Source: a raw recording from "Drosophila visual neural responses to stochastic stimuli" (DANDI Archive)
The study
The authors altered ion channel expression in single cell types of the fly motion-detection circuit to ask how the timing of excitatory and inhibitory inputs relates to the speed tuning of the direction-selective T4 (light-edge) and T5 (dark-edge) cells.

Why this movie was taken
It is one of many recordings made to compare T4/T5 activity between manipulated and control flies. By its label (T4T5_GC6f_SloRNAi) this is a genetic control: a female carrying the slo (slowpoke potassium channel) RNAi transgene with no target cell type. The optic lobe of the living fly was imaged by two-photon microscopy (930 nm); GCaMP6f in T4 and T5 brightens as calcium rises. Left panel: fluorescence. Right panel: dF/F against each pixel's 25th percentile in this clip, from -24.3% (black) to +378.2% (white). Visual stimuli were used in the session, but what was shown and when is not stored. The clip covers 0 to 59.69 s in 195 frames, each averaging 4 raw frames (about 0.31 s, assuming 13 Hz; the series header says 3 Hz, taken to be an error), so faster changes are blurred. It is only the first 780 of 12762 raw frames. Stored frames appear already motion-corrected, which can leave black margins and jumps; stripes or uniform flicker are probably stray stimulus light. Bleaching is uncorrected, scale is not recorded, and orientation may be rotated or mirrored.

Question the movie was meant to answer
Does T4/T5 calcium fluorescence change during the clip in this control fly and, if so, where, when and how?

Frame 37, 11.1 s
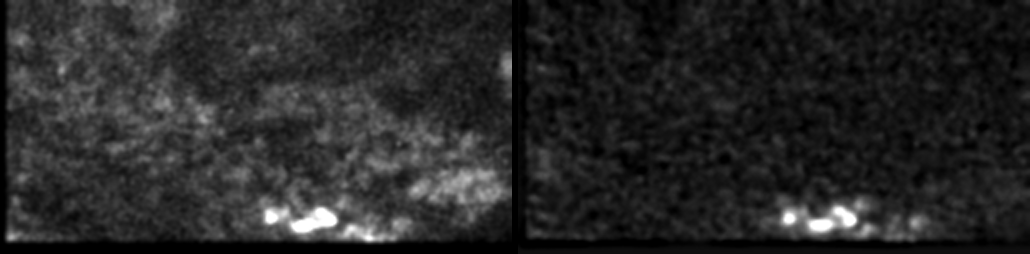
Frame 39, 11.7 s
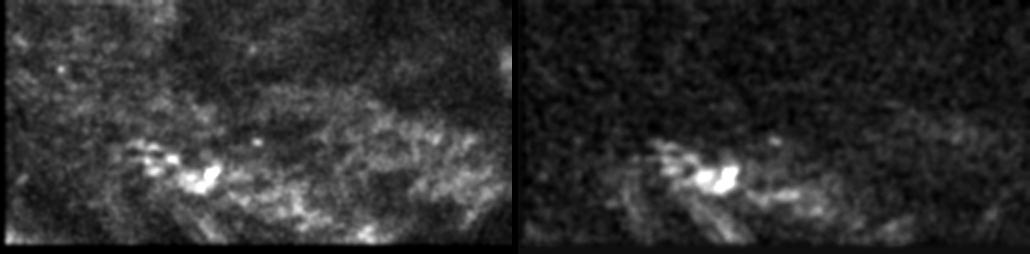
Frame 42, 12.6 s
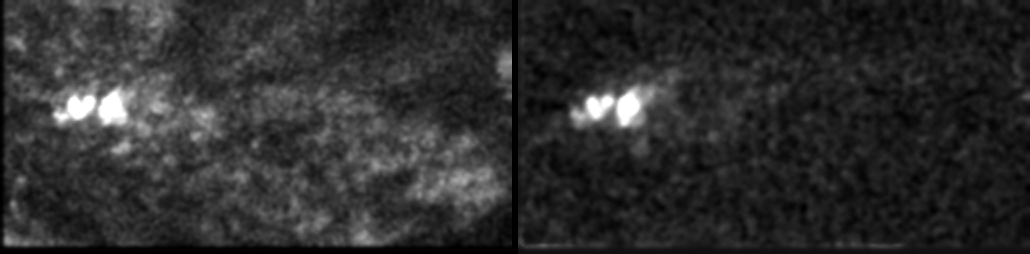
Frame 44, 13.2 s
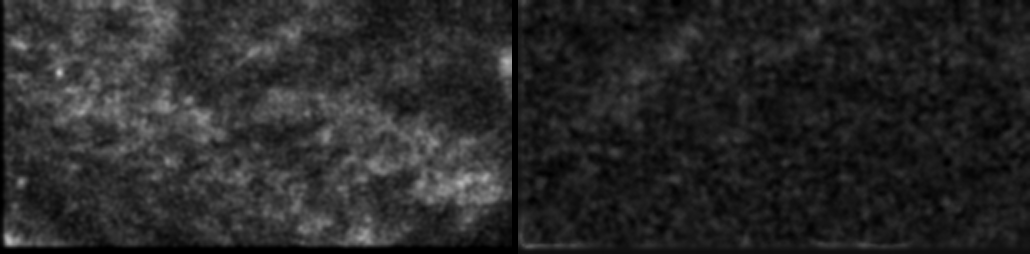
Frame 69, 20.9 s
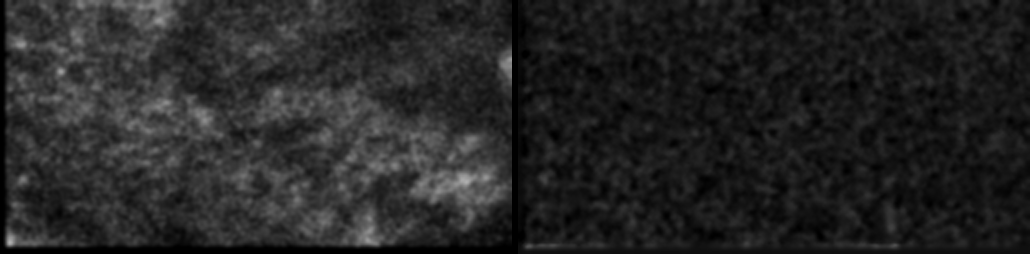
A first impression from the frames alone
The uneven wave intervals fit an even 12 s schedule seen by cells whose receptive fields lie away from the middle of the edge's path. Seen: first signs of waves 1, 2, 4 and 5 come near 10.8, 22.8, 45.5 and 58.8 s, with the main onset of wave 3 at 33.5 s, and wave 5 repeats wave 1 after 48.0 s. Both outward waves are early on a strict 12 s grid, by about 1.3 s at onset. By the rough midpoints of the waves, wave 3 follows wave 1, and wave 4 follows wave 2, by about 22.5 s rather than 24 s. Inference: an edge going one way reaches off-centre receptive fields late and an edge going the other way reaches them early, by the same amount, so the departures are geometry rather than irregular firing. The similar shift in both pairs is a consistency check the notes did not make.

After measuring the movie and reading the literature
Uneven wave timing probably reflects the edge's path
Waves of activity in a fly's motion-sensing cells look unevenly spaced, probably because an edge sweeping one way and then back on an even schedule reaches the same off-centre cells late and then early, but without stimulus times an uneven schedule cannot be excluded.

The test that would settle this, stimulus timestamps, cannot be run: none are stored. Two indirect tests, block-level mirroring after removing the smooth map and covariation across flies, did not support the reading. What remains is narrower than the first reader's account.

T4 and T5 cells report light and dark edges at particular points in the fly's view. If an edge crosses one way and later returns, a cell looking past the middle of the path is reached late, then early. The first reader proposed that this explains the uneven waves.

All five waves are real and at the stated times. Wave 3 follows wave 1 by 22.3 s and wave 4 follows wave 2 by 22.5 s; wave 5 matches wave 1 at 48.05 s. Wave 3 first appears at 32.3 s in one thin patch, before its main front at 33.5 s.

Across the tissue, the return waves run in reverse: slope -0.88 for waves 1 and 3 (112 blocks) and -0.95 for 2 and 4 (39 blocks). Same-direction waves keep their order, 12.12 and 12.18 s apart. Reversal of waves 1 and 3 is seen in 5 of 6 flies, with midpoints of 23.27-23.45 s; the sixth, a heavily motion-shifted recording, fails. Because the maps are smooth, shifted maps look as tight, so this is a whole-map reversal and not a per-cell delay measurement.

Reversal shows opposite sweeps, not an even schedule. Neural times fix only the sum of start times and sweep duration. The shortfall is below 24 s in 6 of 6 flies, which off-centre views would give only if all flies looked to the same side of the path's middle; a schedule with early return sweeps would give it too. Background light, probably leaked from the screen, favours even spacing: its median ramps align 24.0 and 24.2 s apart. But the main movie alone gives 21.1 and 23.2 s, and a reversed sweep leaves similar ambiguity in the light. I put the even schedule with off-centre views at about 70% and an uneven schedule at about 22%.

Frame averaging (0.31 s) is too small to create the 1.5 s shift, but the excerpt contains only one full pass of each direction and polarity. Irregular firing is excluded for practical purposes by similar timing in different flies.

The nearest work opened, PMC8769539, already turns T4/T5 edge-response timing into receptive-field position after delay correction. The source paper could not be read. This is ordinary stimulus geometry at best, with a possible dark-edge delay of 0.1-0.2 s that is below one frame.

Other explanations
Uneven schedule (return sweeps start about 1.5 s early): about 22%. For: neural timing cannot exclude it; the shortfall has the same sign in 6 of 6 flies, which geometry explains only if all views lie on one side of the path's middle (plausible if all were mounted and imaged alike); in the main movie alone the background ramps align at 21.1 s for 1-3 and 23.2 s for 2-4. Against: in the other four movies fitted the 1-3 alignment is 23.8-24.2 s; same-direction waves are 12.1-12.2 s apart; fixed epochs are usual.
Direction-dependent latency: about 5%. Against: 1.5 s is far longer than expected of T4/T5, and a fixed latency would not reverse the map order; a smaller contribution is not excluded.
Irregular or spontaneous firing: under 1%, because clip times are shared by different flies.
Projection, averaging or excerpting artefact: about 2%. The movie is one plane with no depth projection. Averaging four raw frames blurs times to 0.31 s, below the 1.5 s shift but not below the 0.1-0.2 s light/dark residue. The excerpt truncates wave 5 and holds one pass of each direction, so no repeat of the mirror can be tested. Intervals scale with the assumed 13 Hz rate.

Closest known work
PMC8769539 (opened, passages read) is nearest: T4/T5 axon terminals with GCaMP6f, ON and OFF edges in eight directions; response traces are shifted for a measured 9.6 degree delay and back-projected to receptive-field centres. Same: edge-response time gives receptive-field position once latency is removed. Differs: known stimulus; latency from static versus moving stimuli, not opposite sweeps. Left as new: only this reading of one unlabelled recording, no new principle.
PMC13211874 (opened): edges in eight directions; no such timing analysis in the passages returned.
PMC8371135 (opened): receptive fields of T5 inputs; different question.
PMC9450563 (opened): response timing relative to receptive-field centre in mouse retina; distant.
PMC5582866 (abstract only): T4 ON and T5 OFF cells, four directional subtypes each.

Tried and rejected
Results against the reading, or uninformative:
- Map-shift nulls do not support block-level mirroring in most comparisons; exceptions for rho are rec_15982723 (p 0.015 and 0.018).
- After removing a smooth map, waves 1-3 residuals are negative in main (-0.30) and rec_15982723 (-0.94), but not clearly in rec_15983036 (+0.08) or rec_15982769 (-0.18). The positive controls are mixed: same-direction residuals should be positive, but waves 1-2 give -0.16 in main and -0.46 in rec_15982723, so this test is unreliable at 0.31 s sampling.
- Across flies, geometry predicts a negative relation between wave-1 and wave-3 times: r -0.54, p 0.28, slope -0.25 (n=6); waves 2-4 r 0.09, p 0.97 (n=5). Not supported; I had earlier counted fly differences in favour and withdraw that.
- Background ramps in single movies are inconsistent: light-dark lag 12.0-14.3 s (ramps 1-2) and 11.1-15.1 s (3-4); 2-4 alignment 23.2-25.3 s; wave-4 onset 44.1-47.2 s; mirror half-sums 22.3-23.3 s. rec_15983398 was left out of the median because calcium signal contaminates its background; rec_15982723 was left out for motion dips.
- Matching the first frames to 48 s later found nothing (r -0.16).
- The t5-t1 match is near 48.05 s in 4 of 6 movies (r 0.34-0.83), uninformative in rec_15982908 (r -0.11) and at the search limit of 49.0 s in rec_15982769.

